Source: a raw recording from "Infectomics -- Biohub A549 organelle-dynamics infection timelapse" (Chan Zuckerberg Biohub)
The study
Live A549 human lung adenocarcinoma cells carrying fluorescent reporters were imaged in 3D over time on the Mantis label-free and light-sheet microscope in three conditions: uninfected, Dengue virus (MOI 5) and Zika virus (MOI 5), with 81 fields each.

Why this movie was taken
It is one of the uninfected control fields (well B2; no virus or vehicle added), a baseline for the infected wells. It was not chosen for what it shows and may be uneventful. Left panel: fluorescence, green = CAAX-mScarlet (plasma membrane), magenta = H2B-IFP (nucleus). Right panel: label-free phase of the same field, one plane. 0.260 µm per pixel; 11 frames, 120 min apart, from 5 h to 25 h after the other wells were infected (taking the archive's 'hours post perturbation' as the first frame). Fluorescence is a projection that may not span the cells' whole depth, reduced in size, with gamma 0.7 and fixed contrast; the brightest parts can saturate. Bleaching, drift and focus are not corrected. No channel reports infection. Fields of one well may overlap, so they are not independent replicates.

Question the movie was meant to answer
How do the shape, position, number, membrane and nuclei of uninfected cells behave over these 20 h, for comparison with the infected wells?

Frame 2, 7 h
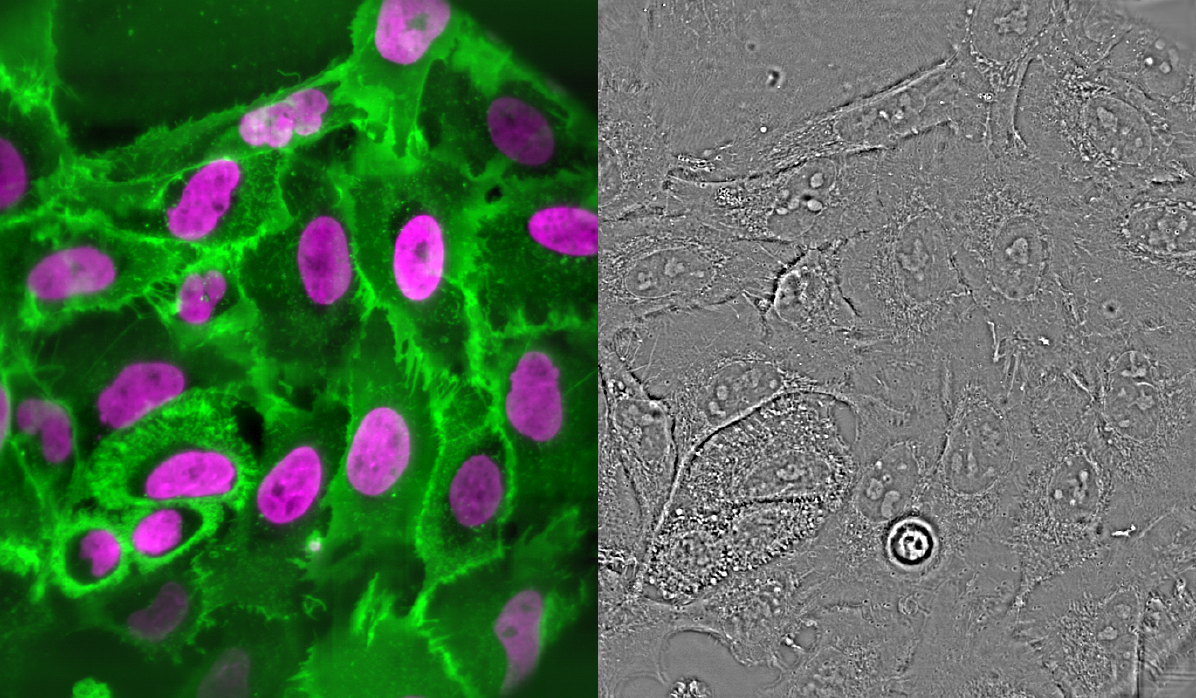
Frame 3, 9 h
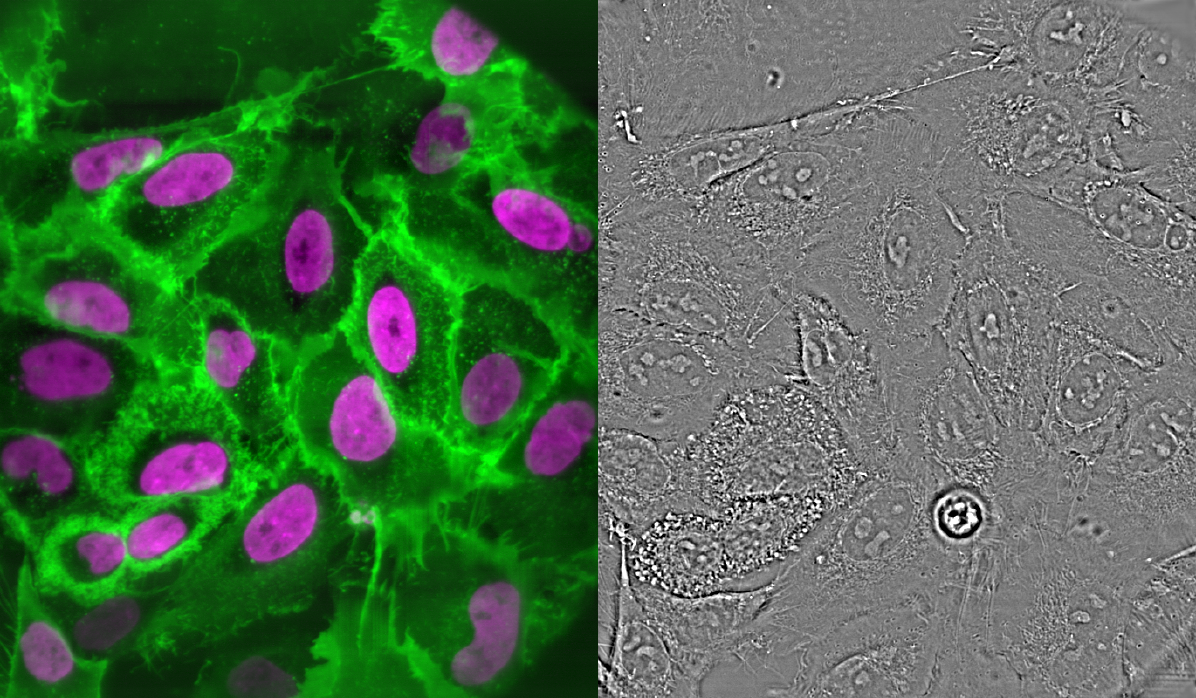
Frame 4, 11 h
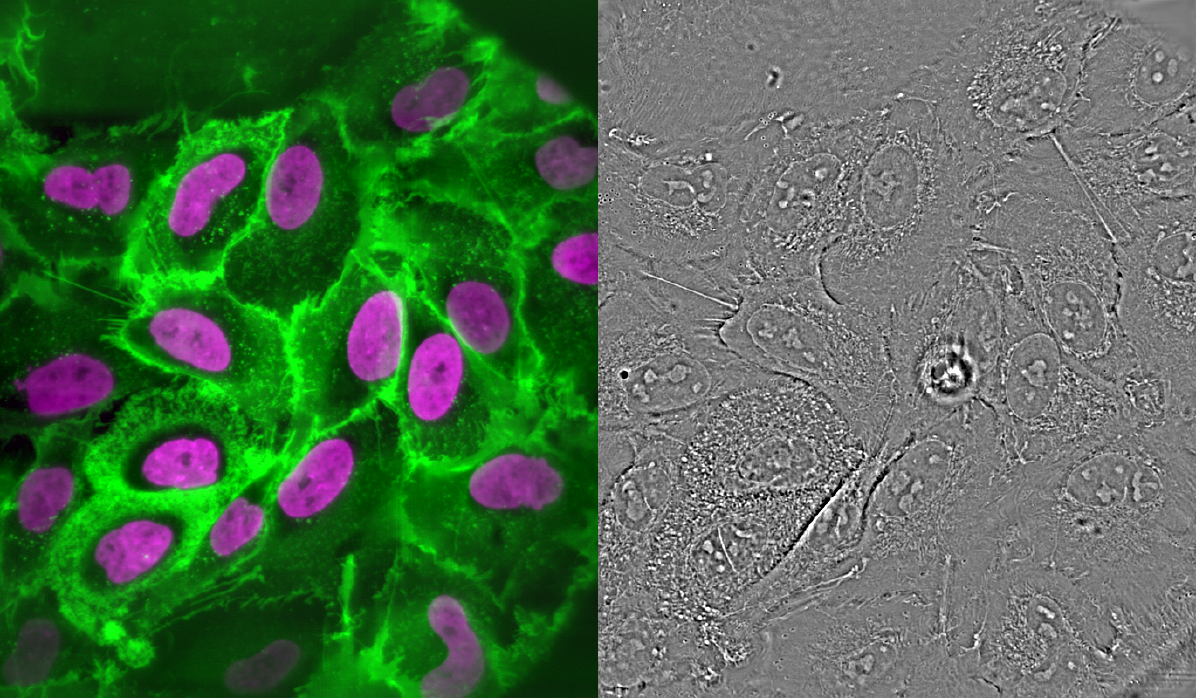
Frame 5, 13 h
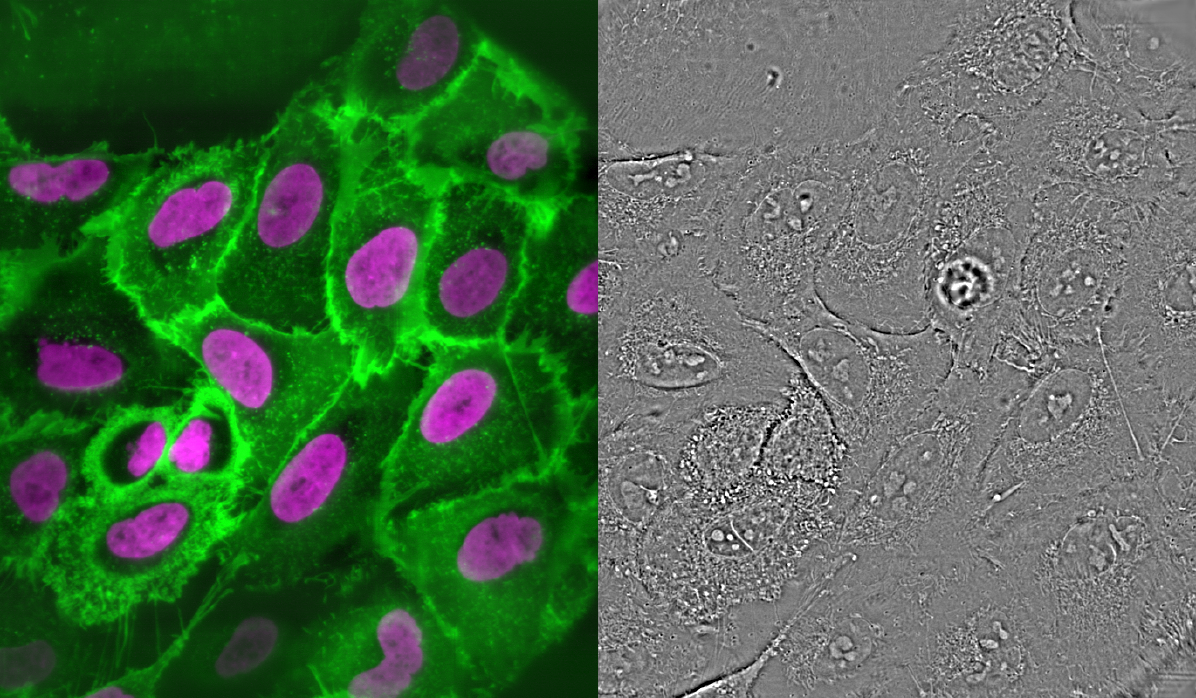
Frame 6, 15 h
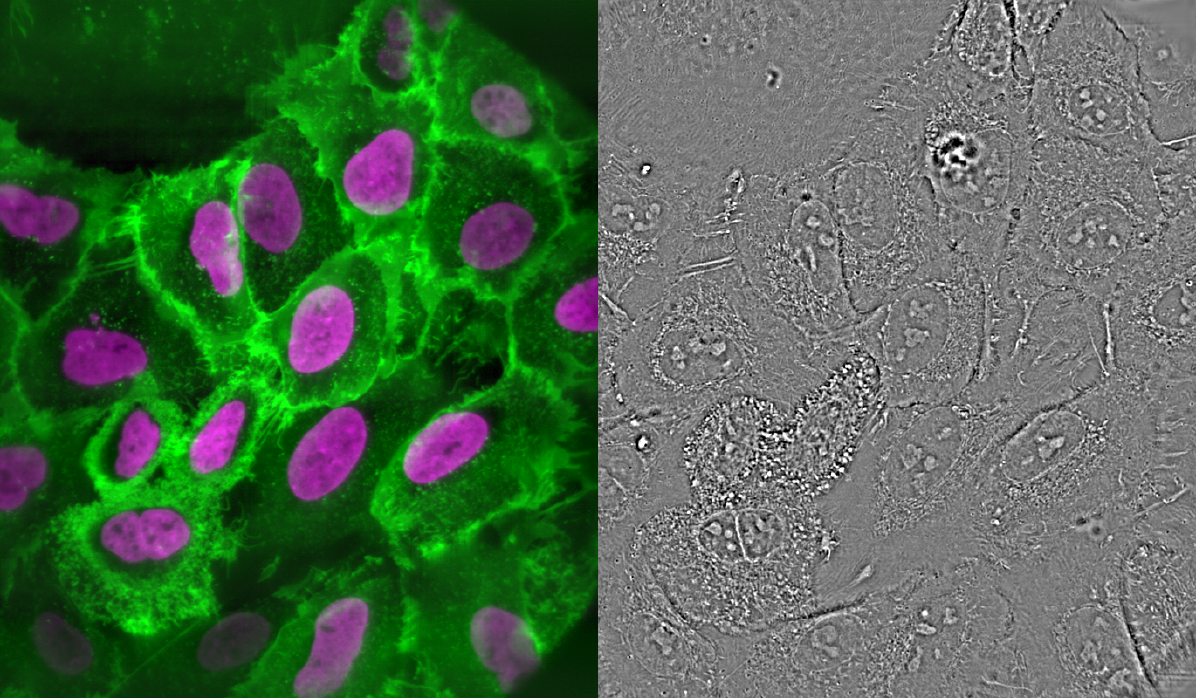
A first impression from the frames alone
Two neighbouring granular cells, possibly sisters, both probably fail to complete division about 6 h apart. The lower cell shows two small nuclei with CAAX between them at 7 h, which abut in one outline from 11 h. The upper cell shows paired compact nuclei with a deep cleft at 13 h, which are joined by an H2B thread at 15-19 h and abut in one outline from 21 h. Both pairs keep a phase line where the nuclei meet. Two failures in the only two visibly granular cells, while the 19 h and 23 h divisions elsewhere separate, look less like independent accidents than a shared cell-intrinsic defect, such as an inherited chromosome or cytoskeletal lesion or a polyploid lineage. Their relatedness is inferred from adjacency and shared granularity. No virus was added.

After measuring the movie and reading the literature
Two touching cells each divide, then re-merge
In an uninfected culture of lung cancer cells, two cells lying side by side each split in two about six hours apart, stayed split for a few hours, and then merged back into single cells with two nuclei; a strand of DNA joined the nuclei in one of the two, and in a third cell, in another field of the same well, that did the same.

What cannot be tested comes first: the movie starts too late to show whether the two cells are sisters, no DNA content or z-stack is available, and a failure rate needs many more fields. The shared-defect idea therefore stays a guess.

What is seen is firm. Two adjoining cells with coarse cytoplasm are each mononucleate at 5 h. By 7 h the lower is two compact nuclei in two membrane-bounded halves; by 11 h the halves are one cell with two nuclei pressed together. The upper does the same from 13 h to about 19-21 h. The CAAX peak between nuclei is 9 then 5 in the lower cell and 8, 8, 6 in the upper, and falls to 1.5 or less in every later frame measured; lasting boundaries read 4-8. Separation was made and then lost, in 2 of 2 cells. The projection could make stacked cells look merged, but it would not remove a bright interface and leave nuclei abutted with a phase line for hours. Saturation is at most 0.08% of H2B pixels in the frames checked and does not bear on the loss of membrane.

A thin H2B thread joins the upper daughters at 15, 17 and 19 h, above four of four clear-gap controls. A bridge holding back abscission is its likely cause, by inference. In the lower cell, no thread is shown; its cause is open.

Does this mark a special lineage? The evidence is thin and partly against. In control field 003000 a flat cell of ordinary texture divides by 7 h, carries a thread from 9 to 21 h while its nuclei drift some 210 px (about 55 µm) apart, and then collapses to one cell with abutting nuclei and a phase line. Another field holds an old multinucleate cell. My rough tally is 2 of 2 granular against 1 of about 8 other divisions (p about 0.07, chosen post hoc), and one of the reader's two comparison divisions is followed for only 2 h. H2B content shows no doubled ancestor. For the idea: the pair is the coarsest in its field for part of the movie, and both split H2B unequally (1.8, 1.6 against 1.1-1.2), though that ratio is unstable in the third case.

The record is silent. Published work shows bridges regressing furrows 4.6-12 h after anaphase (PMC3343085) and lung cancer sisters re-fusing under asbestos (PMC4891019). This is a clear spontaneous case of a known event. Its use is as a caution: binucleate cells arise in this uninfected well and should not be read as virus-induced fusion. Earlier frames and a count over the 81 control fields would decide the rest.

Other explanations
1. Independent accidents in a line with a background of failure: about 50%. For: the flat cell in 003000 (ring SD 36.0, field median 34.6) and an old multinucleate cell in 005007. Against: both neighbours fail while other divisions separate.
2. Shared inherited lesion (first reader): about 20%. For: adjacency, texture, both fail, both split H2B unequally. Against: bridge shown in only 1 of 2, no raised H2B, a non-granular cell also fails, kinship unseen.
3. Shared local conditions (thick, crowded, phototoxicity): about 25%. For: both compact and packed. Against: 003000 failed while spread. No unilluminated control, so light damage is untested.
4. Optical overlap of separate cells in the projection: under 7%. Against: interface CAAX falls to about 1.3 where persistent boundaries read 4-8, and the nuclei share one outline for at least 4 h (upper) and 14 h (lower).
5. Fusion of unrelated cells: under 3%. Each pair arises from one nucleus within 2 h, and a thread joins one pair.

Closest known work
NEAREST: PMC3343085 (opened; passages). H2B-GFP mammary epithelial cells: persistent chromatin bridges cause furrow regression and binucleation 4.6-12.0 h after anaphase onset (3 of 14 bleomycin-treated cells). Same: thread, delayed regression, binucleate product, hours (upper cell about 6 h). Differs: telomere dysfunction or bleomycin, another line, no neighbouring pair.
PMC4891019 (opened; passages): sisters of RPE-1 and LC-HK2 lung cancer cells approach and fuse late in cytokinesis (7 h in one RPE-1 cell). Same course; differs: chrysotile fibres.
PMC12217976 (opened; passages): unresolved DNA bridges, abscission checkpoint, binucleation; replication stress and BLM loss.
PMC4718638 (opened; passages): says persistent bridges can end in furrow regression or delayed abscission.
PMC6299096 (opened; passages): colon cancer sisters correlated in division time (rho 0.73) and death time; not about cytokinesis failure.
PMC8699595 (abstract only): abscission checkpoint review.
LEFT AS NEW: only a spontaneous instance in untreated A549, and the juxtaposition of two such cells. Ten searches found no paper on both sisters failing cytokinesis in A549; that is a limited search.

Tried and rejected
Granularity as a unique marker or requirement of failing cells: rejected. Polyploid ancestry: no raised H2B at 5 h, weak test. Optical overlap: made unlikely by CAAX with positive controls. A thread in the lower pair: z 3.1 at 7 h, above controls (up to 2.3) but over a 9-row gap where nuclear glow contributes; not claimed. Unequal H2B as a predictor of failure: unstable in 003000. In 003000 a neighbour lies between the daughters at 11-17 h, so some of its interface CAAX (3.1-8.2) may belong to that neighbour; its thread and final merging are the firmer evidence. Mis-segmented controls in checks (main f10 and 007006 f8b, 008002 f8) were discarded.

